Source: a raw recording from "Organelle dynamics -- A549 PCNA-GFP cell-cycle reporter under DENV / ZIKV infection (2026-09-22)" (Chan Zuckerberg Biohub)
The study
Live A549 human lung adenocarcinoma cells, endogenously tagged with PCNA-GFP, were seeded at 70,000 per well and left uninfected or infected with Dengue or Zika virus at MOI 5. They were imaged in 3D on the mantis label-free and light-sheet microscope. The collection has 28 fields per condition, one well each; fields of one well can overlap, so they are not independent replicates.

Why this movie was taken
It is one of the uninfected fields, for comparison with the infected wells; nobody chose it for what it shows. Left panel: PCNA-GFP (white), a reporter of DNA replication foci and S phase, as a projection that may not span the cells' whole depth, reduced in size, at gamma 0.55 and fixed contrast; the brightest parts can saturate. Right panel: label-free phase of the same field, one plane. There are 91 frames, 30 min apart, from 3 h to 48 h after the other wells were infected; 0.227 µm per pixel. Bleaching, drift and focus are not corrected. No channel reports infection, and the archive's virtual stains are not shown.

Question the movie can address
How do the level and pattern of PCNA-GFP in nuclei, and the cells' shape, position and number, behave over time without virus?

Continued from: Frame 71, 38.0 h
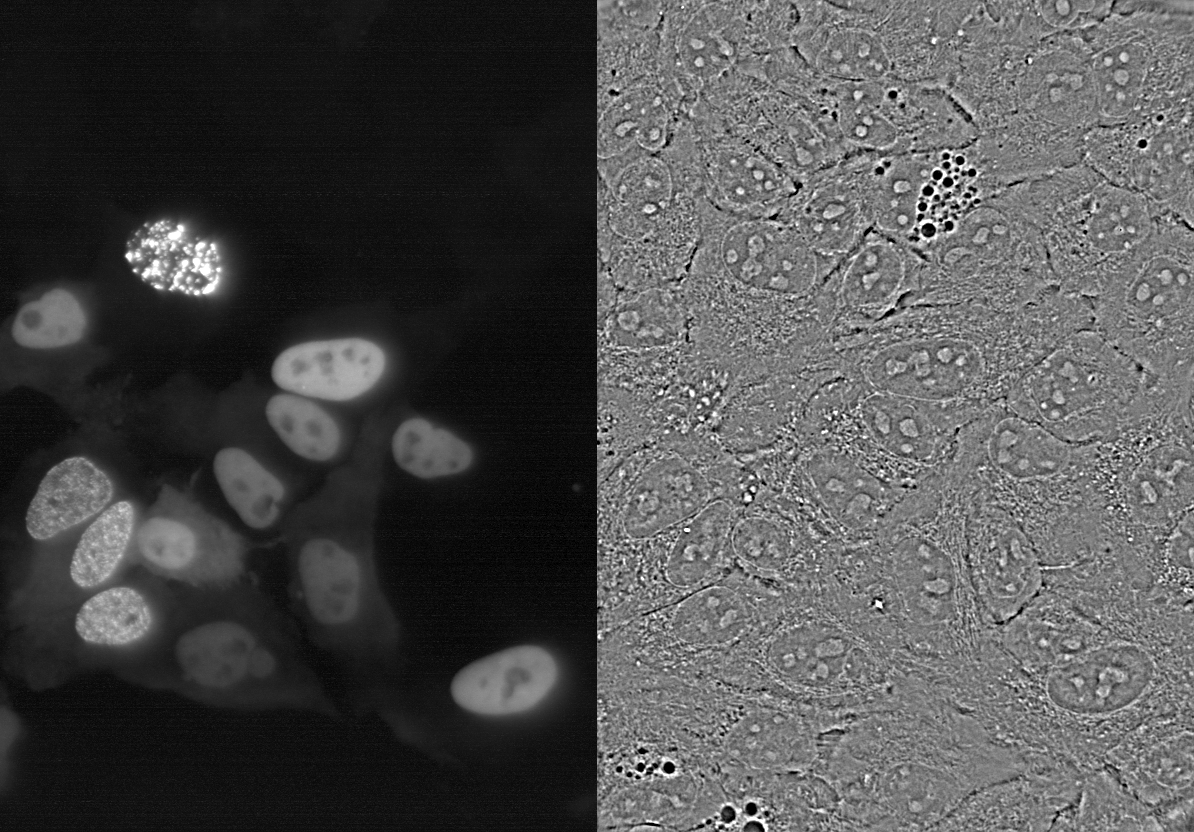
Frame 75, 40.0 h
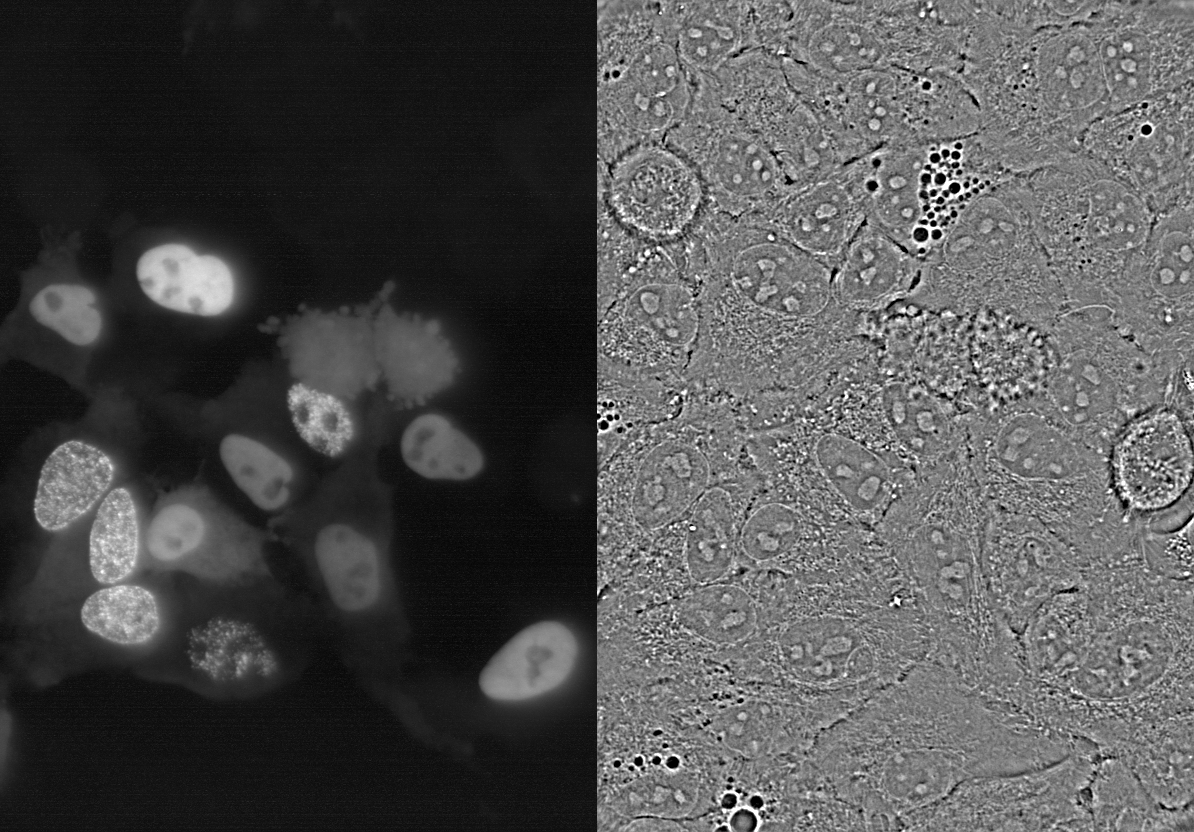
The first-daughter lineage closes a full cycle. The smooth-sided daughter, still nuclear for PCNA at 39.0 h, is round by 39.5 h with the clamp spread through the cell except at a narrow metaphase band, and is two blebbing daughters by 40.0 h. Born at 12.5 h, it therefore took about 27.5 h: roughly 8 h of G1, 17 h of S and 2 h of G2. Its indented sister loses its large foci abruptly between 38.5 and 39.0 h, leaving a few points that vanish by 40.0 h, so its S phase lasted about 18 h.

Two G1 cells start replicating. The one beside the dividing cell, which gains foci between 38.5 and 39.0 h, is the second daughter born at 19.0 h: it spent about 20 h in G1, against about 11.5 h in its sister, so sisters can part widely. The cell with the probable micronucleus gains foci by 39.5 h, only about 6 h after birth, and the small body gains its own at the same time, so it did not block S entry and its DNA is probably replicating too; its sister stays diffuse.

The lowest cell remains in G2 after about 3 h, longer than the others. Two untagged cells have rounded by 40.0 h, probably for mitosis.

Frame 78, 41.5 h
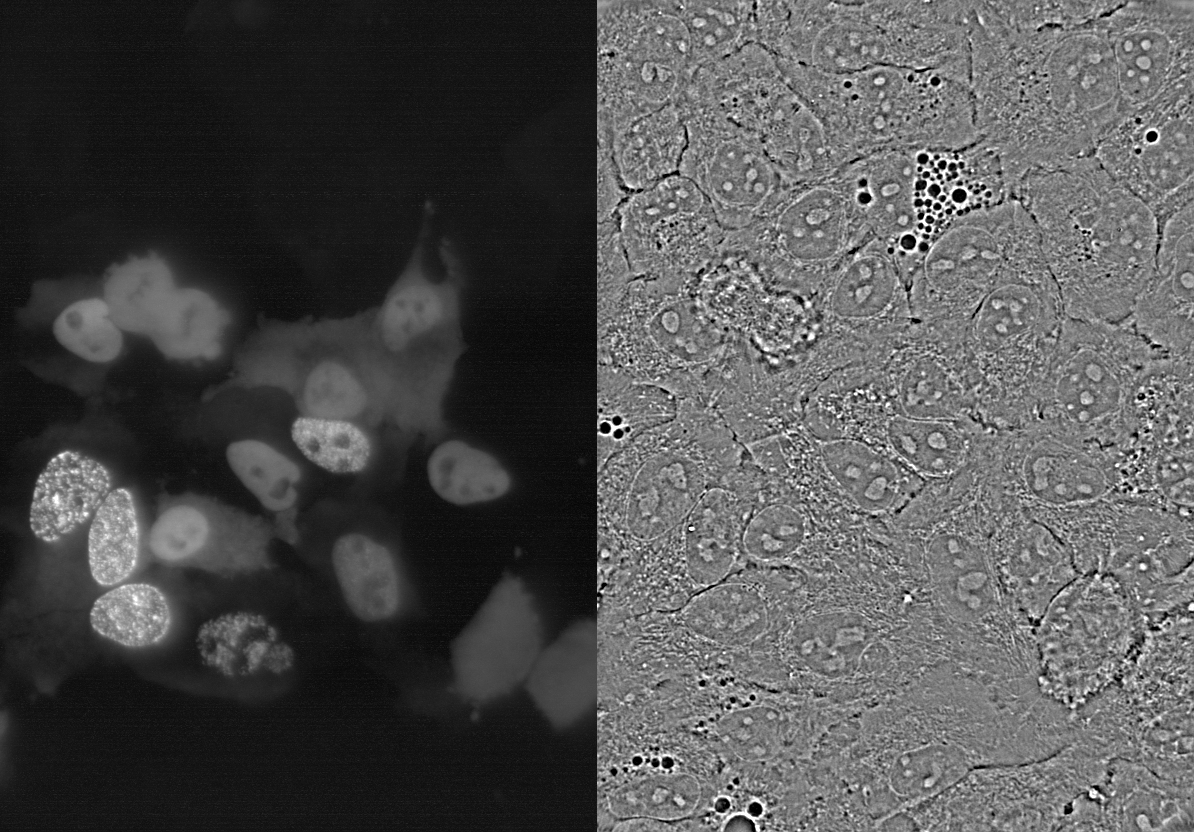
The two remaining late-cycle tagged cells divide, so both first daughters have now completed full cycles. The indented sister's nucleoli fade at 41.0 h while PCNA stays nuclear, fitting prophase; by 41.5 h it is two blebbing daughters. Born at 12.5 h, it took about 29 h, only 1.5 h longer than its sister. The lowest cell still has nucleoli at 40.5 h, is round with a probable metaphase band by 41.0 h, and is two cells by 41.5 h. Its G2 of roughly 3.5–4 h is the longest here.

The daughters born at 40.0 h show PCNA-rich nuclei by 40.5 h and clear nucleoli by 41.5 h, with import resuming as they spread.

The probable micronucleus and its main nucleus both keep dense PCNA foci, so replication in the small body is sustained, not a passing flicker. The diffuse elongated nucleus nearby gains faint texture at 41.5 h, perhaps entering S. The uppermost of the three clustered nuclei coarsens its foci, moving into late S. The right-edge untagged cell forms a blebbing pair by 40.5 h.

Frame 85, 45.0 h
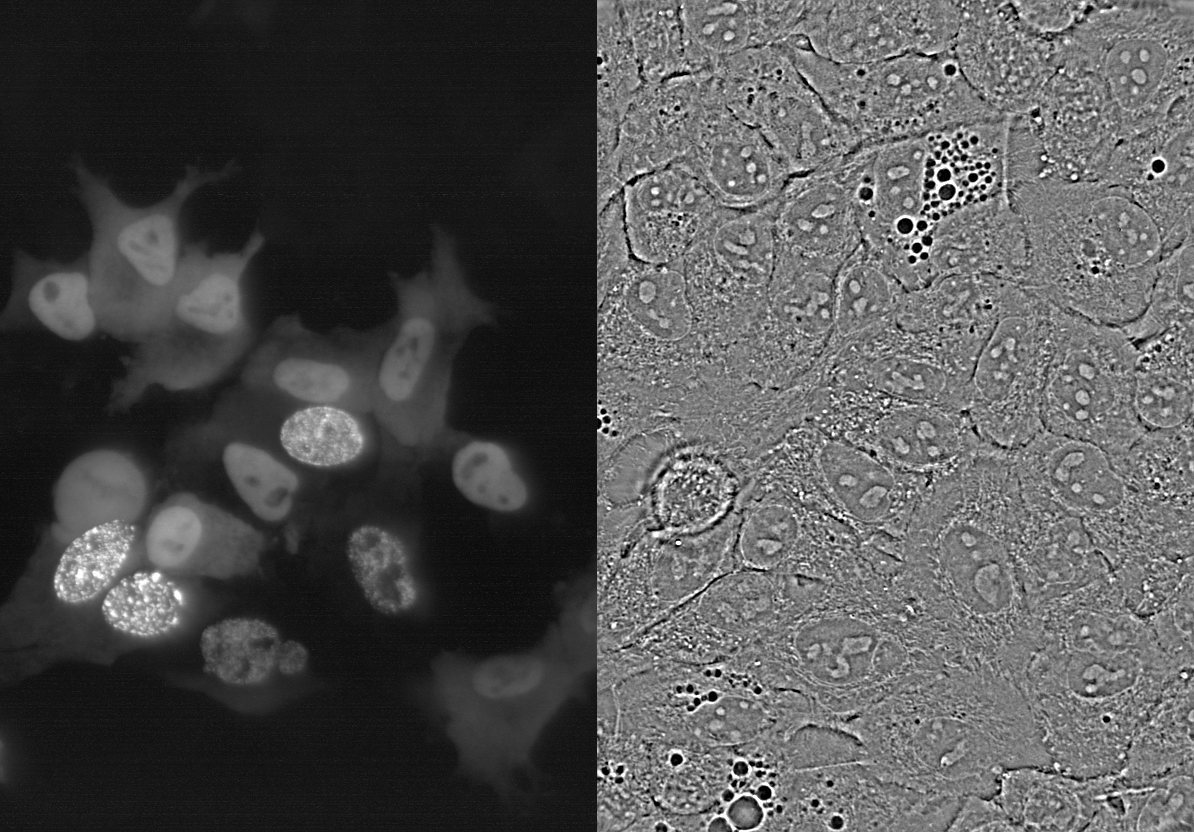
Another tagged cell passes from late S to mitosis, one of the daughters born at 19.0 h. In this uppermost clustered nucleus, PCNA condenses into large, separate foci by 42.5 h, then becomes diffuse with a few residual points by 43.0 h, ending about 12 h of S. Nucleoli are still visible at 44.5 h, but by 45.0 h the cell is round and the clamp fills it, with a faint band, probably the metaphase plate; G2 again took about 2 h. Its sister, delayed in G1, is still in S with fine foci. The cluster's other two nuclei coarsen their foci, the lower one more strongly, moving into late S.

The elongated nucleus suspected of entering S has clear foci by 42.0 h. It is the micronucleated cell's sister, so its G1 lasted about 8.5 h against 6 h. The probable micronucleus is now distinctly set apart and retains foci, strengthening the case that it replicates.

Of the two pairs born at 41.5 h, one shows faint nuclei by 42.0 h; in the other a nucleus is clear only by 44.0 h, so PCNA reimport differs. The PCNA-rich neighbour stays diffuse. Three untagged cells round by 44.0 h, probably dividing.

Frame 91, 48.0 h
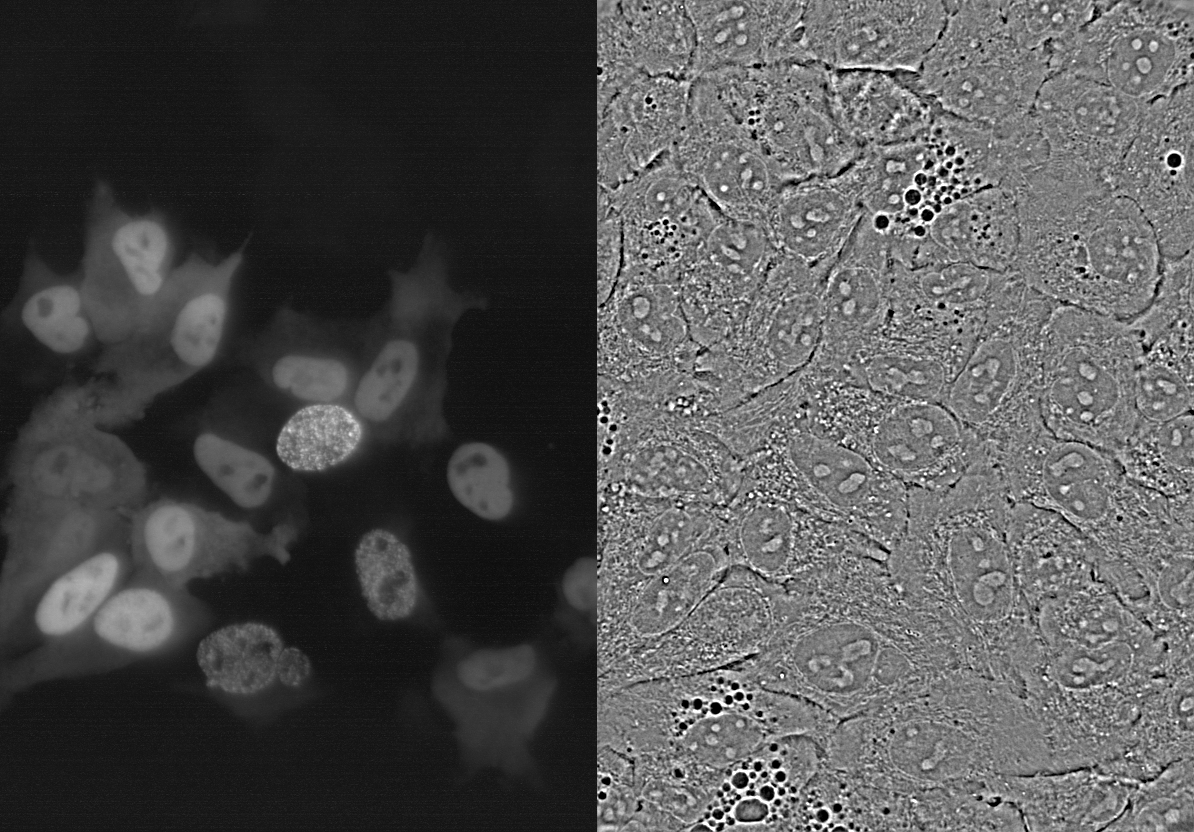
The last two clustered cells finish copying their DNA about an hour apart. In the lower, PCNA gathers into large foci at 45.5 h, leaves a few bright points by 46.0 h and is diffuse by 46.5 h; its neighbour repeats this from 46.5 to 47.5 h. Unloading again takes under an hour or so. Both keep clear nucleoli at 48.0 h, fitting G2.

The mitotic cell is two blebbing daughters by 45.5 h and flattens by 46.0 h. Born at 19.0 h, it has completed a cycle of about 26.5 h, close to the 27.5–29 h of the first daughters. PCNA reimport lags behind spreading: one nucleus is faintly visible from 47.0 h, and both remain weak at 48.0 h.

The micronucleated cell keeps fine foci in both bodies after 8.5 h, and two other nuclei remain in S. The PCNA-rich neighbour is still diffuse 27 h after its birth. An untagged upper cell retracts by 48.0 h, perhaps for mitosis.

About 17 tagged nuclei now occupy the field, against 10 at the start. Migration contributes, but the divisions and largely continuous sheet show sustained proliferation without virus.

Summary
These uninfected A549 cells run an unsynchronised but ordered cycle, read from where PCNA-GFP sits. In G1 the clamp is diffuse in the nucleoplasm. It loads at replication forks as many fine foci, gathers into large, separate foci in late S, then unloads, usually within about an hour. After G2 the envelope opens and PCNA fills the rounded cell; the daughters respread and concentrate it in their nuclei again.

Three cells show the whole sequence from birth to division. Two daughters born at 12.5 h entered S by 20.5 and 21.5 h, finished at about 37.5 and 39.5 h, and divided by 40 and 41.5 h, giving cycles of about 27.5 and 29 h. A cell born at 19.0 h cycled in about 26.5 h. Across cells, G2 was short (about 1–4 h) and S took about 12–22 h, while G1 or a G1-like pause ranged from about 6 h to more than 26 h. That S phase is longer than the 7.6–10.1 h averages reported for three other human cell types (PMC6423720); this movie cannot say whether line, tag, light or culture is the cause. Untagged cells also divided repeatedly, and the sheet stayed largely continuous and became more crowded.

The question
The movie answers this clearly for pattern in this one field, but only partly for level and number. Without virus, nuclear PCNA changes with cell-cycle stage and shows no sustained loss across the population: fine foci at 16.5 h, mitotic dispersal at 27.5 h, large late-S foci beside smooth nuclei at 38 h, and foci still present at 48 h. Cells spread, migrate, and round for mitosis, then flatten again. Tagged nuclei rise from 10 to about 17, through division plus some migration. Absolute levels are uncertain because of saturation, depth, and uncorrected bleaching. Many cells lack detectable tag, and one field without infected wells cannot isolate a viral effect.

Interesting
1. One daughter of the cell with a 22 h S phase carries a probable micronucleus from 34.0 h, and PCNA foci appear in both bodies together at 39.5 h and persist to 48 h. Replication stress may have caused missegregation; in other cells it does produce micronuclei just after mitosis (PMC2851613). Replication there is likely; origin is a guess, and a nuclear lobe remains possible. Test with histone and lamin markers, EdU, and mild aphidicolin.

2. Sisters can wait very differently in G1: about 11.5 against 20 h in one pair, and 12 against more than 27 h in another; two further cells paused at least 20–26 h before replicating. In unstressed U-2 OS cells daughters differ little, and replication stress widens the gap (PMC12176655); S-phase damage can also act through p21 (PMC5364389). The variation is well supported; the cause is not. Test with CDK2 and p21 reporters in tracked sisters.

3. Dark, round cytoplasmic bodies fill more cells at 48 h than at 3 h (roughly 4 large ones detected at first, 57 at the end), and cells packed with them divide. A second field of this well shows a similar rise and a third almost none, so it is patchy. They may be vacuoles or lipid droplets: they look less dense than nucleoli, whereas lipid is optically dense, but a single phase plane can mislead. Stain with neutral-lipid and lysosomal dyes and compare densities and media; flaviviruses also alter droplets, so this baseline matters.

